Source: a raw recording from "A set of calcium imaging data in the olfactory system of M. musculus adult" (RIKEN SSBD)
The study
The authors use two-photon GCaMP imaging in living adult mice to compare activity during nasal airflow and during odors at several dilutions, in sensory neurons, their axon terminals in glomeruli, and mitral/tufted cells.

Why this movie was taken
It is one recording of many, probably field of view 1, trial 7 (inferred from the file name). A tracheotomized mouse receives artificial sniffing, one cycle per 0.6 s (inferred). GCaMP3 reports calcium in mitral/tufted cells, inferred to be dendrites in glomeruli. The odor is benzaldehyde 1:100 (inferred from the label), given for 12 s. Stimulus and sniff times are not recorded; odor onset near 55 s is only inferred from sampled trials of the series. Both panels show the same 509 x 24 µm strip, 0.66 µm per displayed pixel. Top: fluorescence, lightly smoothed. Bottom: dF/F against the mean of 48-53 s, blurred by 4 µm: black no change, red +30%, yellow +80%, white +150% or more, blue -25%, cyan -50%. The 264 frames are 0.106 s apart, each the mean of 3 scans, from 48.0 to 75.9 s of an 81 s recording. No motion or bleaching correction.

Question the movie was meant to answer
Does calcium signal in this strip change around the odor exposure, and if so where, when and in which direction?

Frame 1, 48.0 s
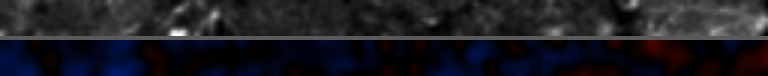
The strip probably crosses several glomeruli of the olfactory bulb, where mitral and tufted cells spread dendritic tufts to receive glutamate from sensory axons. Each glomerulus collects axons from sensory neurons sharing one odorant receptor, so benzaldehyde should excite only some of them, while periglomerular and other interneurons can inhibit the rest. GCaMP3 brightens as calcium enters these dendrites through synaptic receptors and voltage-gated channels, and because it decays over hundreds of milliseconds, it blurs spikes and partly smooths the 0.6 s sniff rhythm. Airflow alone can drive sensory neurons, which are mechanosensitive as well as chemosensitive, so the tufts need not be silent before odor. The experiment asks whether strong benzaldehyde adds to, or suppresses, that background.

Now, about 7 s before the inferred odor onset, the dendrites appear to be at rest or in ongoing low-level activity. Resting fluorescence is uneven, with a brighter fibrous patch at one end that is probably dense tuft neuropil, a few bright spots that could be thick dendrites or cell bodies, and dark gaps that may be vessels or unlabelled cells. Calcium sits slightly above the baseline mean in that patch and slightly below it at the opposite end; one frame cannot separate sniff-linked fluctuation from noise or small tissue movement.

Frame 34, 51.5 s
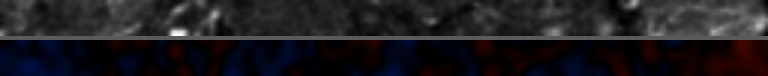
The tufts are active before any odor, and at one end of the strip they follow the sniff cycle. The territory opposite the fibrous patch, together with the oblique processes beside it, gains and loses calcium every 0.6 s, the inferred sniff period, swinging from about -6% to +10%, with crests near 48.4, 49.0, 49.6, 50.2 and 50.8 s. Airflow probably drives this: in other mouse work, sensory neurons and bulb output neurons lock to the sniff without odor, at least partly through mechanosensation (PMC7378796). The beat falls from about 7% to 2% just past the oblique processes, and continues weakly in the tufts beyond. Such an edge, with no matching sideways tissue movement, makes motion an unlikely cause. The beating tissue is about 150 µm wide; glomeruli have a median effective diameter near 78 µm (PMC12686850), so it may hold two.

The fibrous patch behaves differently. Its calcium wanders irregularly between about -6% and +7%, low near 48.5 and 50.5 s and high near 49.0 s, with little sniff rhythm. Bursts of external tufted cells, or interneuron inhibition, could produce such slow shared changes within one glomerulus. An odor response must exceed or outlast both kinds of background.

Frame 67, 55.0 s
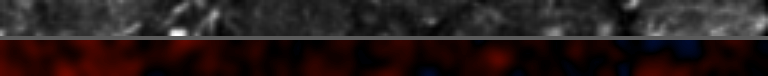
The two ends of the strip keep their separate kinds of background activity, and nothing yet stands out as an odor response. The opposite end and the oblique processes continue their sniff-paced beat, cresting about every 0.6 s at 51.9, 52.6, 53.2, 53.8, 54.4 and 55.0 s and sinking to about -5 to -8% between crests. At 54.4 s the oblique processes brighten with the territory they border, as they do in each cycle, so they probably receive the same airflow-linked drive.

Tufts in the fibrous patch follow a slower, irregular course: up to about +7% near 52.7 s, down to about -7% at 54.2 s, and near baseline by 55.0 s. The ends are uncorrelated, so their occasional agreement is chance rather than a common command. The patch's fall could be interneuron inhibition or calcium clearance after a burst.

At 55.0 s most of the strip is slightly above baseline, but this is the expected crest of the opposite end's cycle and lies within the earlier range. Odor drive would have to break the rhythm or exceed it.

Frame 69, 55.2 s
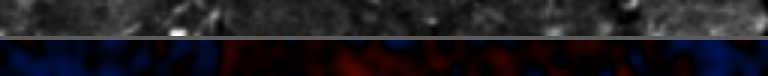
The opposite end and the oblique processes pass from the crest of one sniff cycle into the next trough, so the tufts still show background activity rather than a benzaldehyde response. Calcium there falls from about +6% at 55.0 s to -3% at 55.2 s, no faster or deeper than in the cycles before. The edge again lies at the oblique processes, beyond which the middle tufts stay within about 2% of baseline. Airflow-linked input probably lapses between inhalations while pumps clear calcium; this regular fall needs no added inhibition.

The fibrous patch slips by only a few percent, within its own irregular wandering, and agrees with the opposite end here probably by chance. If odor-driven inhibition had begun, the trough should become deeper than its predecessors or fail to recover, and neither can be seen yet.

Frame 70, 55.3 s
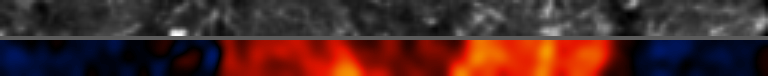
The tufts between the two end territories have now switched on together, the first event that clearly exceeds the background, and it falls close to the inferred benzaldehyde onset. Within one 0.1 s frame, calcium rises from near baseline to about +40% on average in a roughly 100 µm stretch beside the fibrous patch and to about +25% toward the oblique processes, with a dimmer band between, and fine processes stand out in raw fluorescence. Probably two or more glomeruli are responding. Sensory axons have probably released a synchronous burst of glutamate on an odor-laden inhalation, with external tufted cells amplifying it and calcium entering through NMDA receptors and voltage-gated channels.

The end territories are still at about -3%. For the opposite end this is the usual trough of its sniff-paced beat, so odor has not yet added to it, and nothing here requires inhibition. The sharp edge at the oblique processes supports a functional boundary and argues against whole-field movement. Whether the response persists or follows sniffs is still open.

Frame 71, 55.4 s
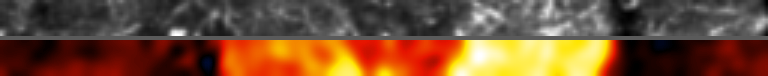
The odor-recruited tufts are still loading calcium. In one 0.1 s frame the strongest stretch, beside the fibrous patch, more than doubles its response, to about +110% on average, and the weaker one near the oblique processes reaches about +55%. GCaMP3 itself takes time to brighten, so part of this climb may report spikes and glutamate release already under way, with external tufted cells probably prolonging the drive. The outer edges have not moved, so the response is growing inside fixed glomerular territories rather than spreading as a wave.

The dim band between them also rises, to about +40%. It may be a third, weakly driven glomerulus or dendrites bordering two, but out-of-focus light from its neighbours could contribute.

Both end territories climb from just below baseline to about +7 to +10%, the upper edge of their earlier range. For the opposite end the next sniff-paced upswing is due now, so airflow alone could explain it. The patch has shown little such rhythm, so its simultaneous rise may be the first sign of odor drive there. No decay has begun, so sniff-following of the odor response cannot yet be judged.

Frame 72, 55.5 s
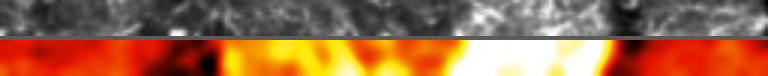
Both end territories now join the response, about 0.1-0.2 s after the middle tufts. In one frame, calcium in the fibrous patch and in most of the opposite end jumps from about +7 to +10% to about +33% on average, beyond their earlier fluctuations, and the patch's fibres brighten in raw fluorescence. At the opposite end this is nearly three times any earlier sniff-paced crest, so odor has been added to its airflow-linked drive. At 1:100, benzaldehyde probably also engages lower-affinity receptors, whose glomeruli reach threshold later in the same inhalation; excitation relayed between glomeruli could also contribute.

Tissue beside the oblique processes rises only to about +11%, the dark gap beside the strongest stretch to about +23%. Scattered light from the middle should be strongest there, so it cannot easily explain the rise at the ends.

The strongest stretch now mostly reaches +150% or more, the top of the display, and its weaker partner reaches about +75%. Calcium entry still outpaces clearance, and no territory shows inhibition.

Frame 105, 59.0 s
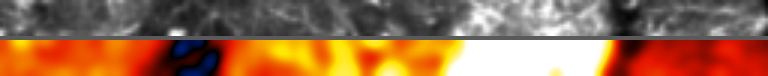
The odor response has become a train of calcium pulses, one per 0.6 s sniff cycle, riding on a sustained rise. Every excited territory pulses, presumably because each inhalation delivers benzaldehyde and releases glutamate again. The second pulse is the tallest in the weaker middle partner (about +105% at 56.2 s) and the fibrous patch (+80% at 56.3 s). The patch then settles into steady swings between about +25% and +60%, while the partner's cycle average eases to about +60%. The opposite end crests near +85-88% at 56.3-57.4 s and averages about +60% by 59.0 s. Both ends crest about 0.1 s after the weaker partner, as at onset, fitting lower-affinity input that reaches threshold later in each inhalation. The strongest stretch exceeds the display's ceiling, but its unclipped fluorescence suggests a peak near +220% at 56.2 s and an average near +175% by 59.0 s. Receptor adaptation, depressed glutamate release and interneuron inhibition could drive these early declines.

The tissue at the oblique processes, which beat with the air before odor, keeps its small beat but averages only about +3% after 58 s. It is probably airflow-driven tissue with little benzaldehyde input. Spots on its bright processes fall to about -5 to -12%, the one nearest the weaker partner since onset. Inhibition, slight defocus or sideways shift could explain these.

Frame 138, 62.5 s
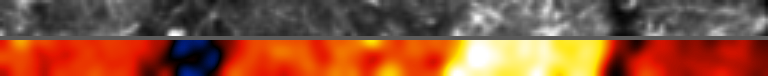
The tufts are still pulsing with each sniff, but the response runs down in some glomerular territories and not in others. Averaged over sniff cycles, the strongest stretch sinks from about +175% to +130% by the estimate from unclipped fluorescence; from about 60 s its troughs drop below the display's ceiling, first on the side toward the fibrous patch. The opposite end falls from about +60% to +43%, and the weaker partner from about +60% to +50%. The fibrous patch does not run down: it still swings between about +25% and +55%, averaging +40%, and is simply near a trough at 62.5 s. Benzaldehyde is therefore still arriving on each sniff, and a decline confined to certain glomeruli points to adaptation of their own sensory neurons, depressed release or local inhibition rather than fading odor or bleaching. After longer odor exposure, other mouse work attributes reduced glomerular responses mainly to sensory neuron adaptation (PMC4585128).

The uneven fall in the strongest stretch could mean two glomeruli or simply a lower starting level. Spots beside the oblique processes reach about -10 to -15% in each trough and recover toward each crest, on top of the tissue's small sniff beat. A slow sideways tissue shift of about 1 µm has begun and can darken the flank of a bright cell there, so inhibition is not needed.

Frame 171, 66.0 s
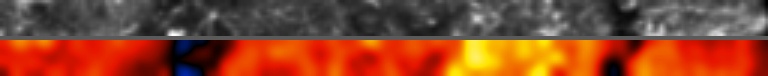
The glomerular territories now diverge: the strongest odor-driven tufts keep running down while the fibrous patch holds steady. Averaged over sniffs, the strongest stretch falls from about +130% to +70%, lowest on its side toward the patch (about +50%, against +70% on the other side at 66.0 s). That persistent gradient fits two glomeruli, though one unevenly driven glomerulus remains possible. The patch still swings between about +22% and +58% on every sniff and averages about +40% throughout. The weaker partner holds near +50%, and the opposite end slips to about +34%. Sniff-delivered odor, bleaching and optics are shared by all of them, so the strong rundown must arise in that glomerulus or its sensory neurons. Strongly driven sensory neurons may adapt most, or fail to fire fully on each inhalation; local inhibition could add to it.

The band between the middle glomeruli also falls, to about +33%, and crests about 0.05 s after both neighbours, so it is a responder in its own right rather than just their scattered light. Beside the oblique processes, tissue continues its small sniff beat. The lowest spot now follows the flank of the bright cell as the tissue slides sideways by about 1.6 µm, so movement is its likeliest cause.

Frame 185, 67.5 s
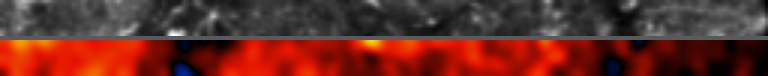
The tufts in the middle glomeruli and the fibrous patch abruptly stop receiving odor-driven pulses. The patch crests as usual at 66.4 and 67.0 s, at about +50%, and the strongest stretch reaches about +70% each time. Both then fall past the depth of any earlier odor-period trough, to about +7% and +23% by 67.5 s, when they should be climbing toward the next crest. The weaker partner drops with them, to about +25%. From 55.6 to 67.0 s the patch and the weaker partner fired 20 pulses spaced 0.6 s apart, strong evidence of sniff-locked drive, and the last falls about 12 s after the first response, as expected if benzaldehyde delivery has ended.

The opposite end does not fall; it crests on time at about +35%. It beat with the air before odor, so airflow may carry it through the first odor-free sniff, perhaps with lingering vapour. The band between the middle glomeruli changes little. This selectivity argues against a whole-field focus shift. Tissue beside the oblique processes also keeps its sniff beat and is simply near a crest at 67.5 s; its low spot at the bright cell stays low, as the sideways shift would predict.

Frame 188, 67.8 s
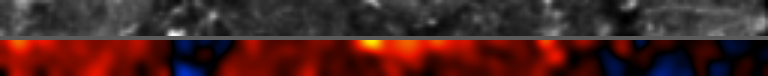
Odor drive continues to lapse in the middle tufts and the fibrous patch, which settle instead of producing the next sniff-locked pulse. The middle glomeruli sink to about +12% and the patch to baseline by 67.8 s. With less glutamate arriving, pumps and exchangers probably clear dendritic calcium faster than it enters, and GCaMP3's own decay may hide an even sharper stop.

The opposite end falls from about +35% at 67.6 s to +20% at 67.8 s, but this is the downswing of its regular sniff cycle, so one more crest is needed to tell whether its raised calcium is ending too.

A focal spot in the band between the middle glomeruli stays near +80%, and processes at the strongest stretch's border toward the patch stay near +30-40%. These could be thick dendrites or cell bodies, which clear calcium more slowly than fine tufts, or individual cells still firing.

Small parts of the patch dip to about -5 to -10%, as they did before odor, so post-odor inhibition is not shown. Tissue beside the oblique processes is back in the trough of its sniff beat, which briefly widens the area below baseline.

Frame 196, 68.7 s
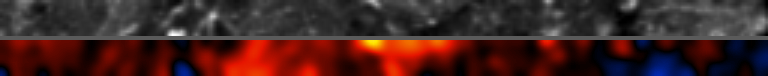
After odor drive lapses, the tufts return to different background states. The opposite end keeps beating with the sniffs, cresting at about +22% near 68.1 s and dipping to +6% at 68.6 s, but its cycle average has dropped from about +30% to just over +10%. Its odor-raised calcium is therefore draining over about a second, more slowly than in the patch, while the airflow-linked beat continues. Lingering vapour or slow calcium clearance could delay it.

The weaker partner stops falling. Its side next to the oblique processes regains calcium, from about +14% to +27% by 68.7 s, while the rest stays near +15%. Residual odor, external tufted bursting or local disinhibition could drive this local rebound.

The strongest stretch eases to about +7%, while the focal spot stays near +80-90%, favouring slow clearance or continued firing in particular cells or dendrites. The fibrous patch averages within about 5% of baseline, with small parts near -10%, as before odor, so post-odor inhibition is not supported. Tissue beside the oblique processes again widens and narrows its low area with the sniff beat.

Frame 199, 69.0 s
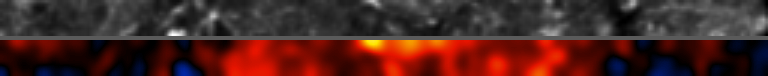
The tufts of the strongest glomerular stretch begin to switch on again, so their decline after the lapse of odor drive was not the end of their activity. Calcium there bottoms out at about +5% at 68.8 s, begins to rise at 68.9 s and reaches about +20% on average by 69.0 s, highest in the processes bordering the fibrous patch. The gain is about 15% in 0.2 s, several-fold slower than the first odor response, so the input is probably weaker: residual benzaldehyde on an inhalation, or an external tufted cell burst. Only the latest frame shows most of the rise, so its persistence is unknown.

The opposite end falls from about +10% to +4% at the same moment, the normal downswing of its sniff beat. During odor these two territories rose almost together, so the new rise comes at a different point in the cycle. The weaker partner holds near +25% next to the oblique processes and +15% elsewhere, the focal spot stays near +80-90%, and the patch averages close to baseline. With neighbours moving differently and landmarks in place, a uniform focus shift is unlikely, and neither end needs inhibition to explain its level.

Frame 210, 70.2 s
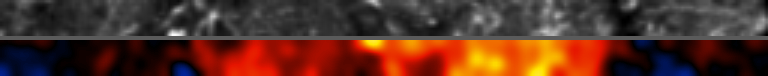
The tufts of the strongest stretch now fire repeated, growing calcium pulses, one per sniff cycle, but at a different point in the cycle than during odor. They crest near 69.1 and 69.7 s, at about +26% and +39%, and climb to about +52% at 70.2 s, at 0.6 s spacing. The opposite end and the oblique processes keep the beat they have held since before odor, cresting near 69.4 and 69.9 s, so the two rhythms are about half a cycle apart; during odor they were within 0.1 s. The opposite end's small dips when the strong stretch rises are therefore its own regular troughs, and inhibition by the strong glomeruli is not needed.

The new input arrives roughly 0.3 s later in the cycle than the odor-period drive. Residual benzaldehyde at low concentration may take longer in each inhalation to bring sensory neurons to threshold; small transients just after odor have been ascribed to incomplete clearance in other artificial-inhalation work (PMC6597857). A switch in which cells dominate is also possible, because mitral and tufted cells lock differently to the sniff without odor (PMC7378796). Receptor recovery and incomplete calcium clearance could make the pulses grow. The weaker partner and focal spot change little, and the patch stays near baseline.

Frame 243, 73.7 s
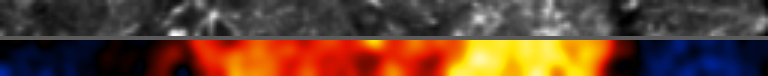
The strongest glomerular stretch builds a second response, sniff by sniff, several seconds after odor drive appeared to lapse. Its crests climb from about +56% at 70.3 s to +72% at 70.8 s, +86% at 72.1 s and +100% at 73.2 s, with troughs about 15-25% lower, so this is a steady ramp of pulses rather than one step. Passive clearance cannot explain it, and odor that is simply washing out should give a fading response. Falling benzaldehyde may relieve depolarization block or other failure in strongly driven, high-affinity sensory neurons, or external tufted cells may be rebounding. Simple recovery from adaptation would be fast, since mouse glomerular responses stayed reduced for minutes after a 30 s odor (PMC4585128). Some mitral and tufted cells do respond to falling concentration (PMC6397952). The ramp stays inside the old borders, still lower toward the patch.

The weaker partner rises from about +21% to +34%. The tissue at the oblique processes also gains, to a cycle average near +15%. The opposite end, still beating half a cycle out of step with the strong stretch, averages about -5% near 72 s and -2% by 73.7 s; the patch slips to about -4%. These shifts are within pre-odor swings, so lateral inhibition or withdrawn drive is not established.

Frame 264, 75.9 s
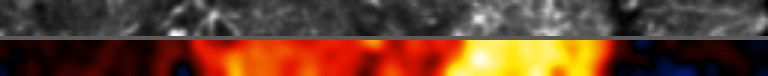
The strongest glomerular stretch sustains its late, sniff-paced response to the last frame, so withdrawal of odor drive, if it came near 67.5 s, did not return these tufts to rest. Its pulses still crest every 0.6 s, at about +95-105%, and the cycle average creeps up from about +90% to near +100%, highest around a bright spot with radiating processes, probably a thick dendrite or cell body. The weaker partner rises to about +40%, and the focal spot stays near +60-80%. Continued drive from lingering benzaldehyde, recovered sensory neurons or external tufted bursting remains possible.

The opposite end has returned to its pre-odor behaviour, swinging between about -8% and +8% around baseline on each sniff, and the fibrous patch stays between about -8% and +1%. The opposite end is high when the strong stretch is low and low when it is high, through every cycle, because the two follow the same sniff clock about half a cycle apart. The opposite end has kept nearly its pre-odor timing, so it is the strong stretch whose drive comes at a new phase. Inhibition of the ends is not needed to explain these swings.

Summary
Mitral and tufted cell dendrites gather glutamate from sensory axons within glomeruli, so calcium in this strip rises and falls in fixed territories. Before odor (48.0-55.2 s), the end opposite the fibrous patch beats every 0.6 s, the inferred sniff period, by about 6% either way, probably through airflow; the patch wanders irregularly. At 55.3 s the middle territories switch on, and both ends join by 55.5 s, probably because strong benzaldehyde also engages lower-affinity receptors. The response is a train of sniff-locked pulses on a sustained rise. The strongest stretch peaks near +220% (estimated from unclipped fluorescence) at 56.2 s and runs down to about +55% by 66.8 s. The opposite end and weaker partner decline less, and the patch holds near +40% from 57 to 67 s. After the pulse at 67.0 s, about 12 s after onset, the middle and patch collapse within a second, consistent with odor ending; the opposite end drains by about 70 s while still beating. From 69.0 s the strongest stretch reactivates in growing pulses, now about half a cycle out of step with the opposite end, and averages about +90-100% from 73 s to the end.

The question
Yes: calcium changes strongly, and the dominant direction is up. The middle territories rise at 55.3 s and the ends at 55.5 s, beyond every earlier fluctuation. Excitation follows each sniff for about 12 s, ends near 67.1-67.8 s, and returns in the strongest stretch and, weakly, its partner. Where, when and direction of excitation are clear. Three further trials of the same field show the same main pattern, including the late return, so it is not an accident of one trial. Attribution to benzaldehyde remains partial, because stimulus and sniff times are unrecorded and there is no air-only control. Decreases are small: the ends' later dips resemble those before odor, and inhibition remains unproven.

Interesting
1. The strongest stretch reactivates after the apparent odor offset (69.0 s onward), with pulses about 0.3 s later in the sniff cycle than during odor; the opposite end keeps nearly its old timing. The same shift occurs in the other three trials. Lingering dilute odor with longer latency, sensory neurons released from failure at high concentration, a change in the dominant cells, or external tufted rebound could cause it. I am confident of the event and phase change, but not of the cause. Recorded sniffs, photoionization measurement of odor, dilution series and axon-terminal imaging would separate these.

2. Rundown is specific to territories (57-67 s): the strongest stretch falls severalfold while the patch holds near +40%. Shared odor delivery, bleaching or optics cannot explain this; adaptation, failure of strongly driven sensory neurons or local inhibition could. I am confident of the difference. Imaging sensory axon terminals in the same glomeruli would test where it arises.

3. Tissue at the oblique processes beats with airflow throughout but gains little calcium during odor, suggesting airflow drive with little benzaldehyde input. Spots there fall about 5-15%; a sideways shift of about 1.6 µm probably explains the one at the bright cell, but one on a process dims from odor onset, before the shift. I have low confidence in inhibition. A calcium-insensitive second label and local GABA-receptor block would test it.

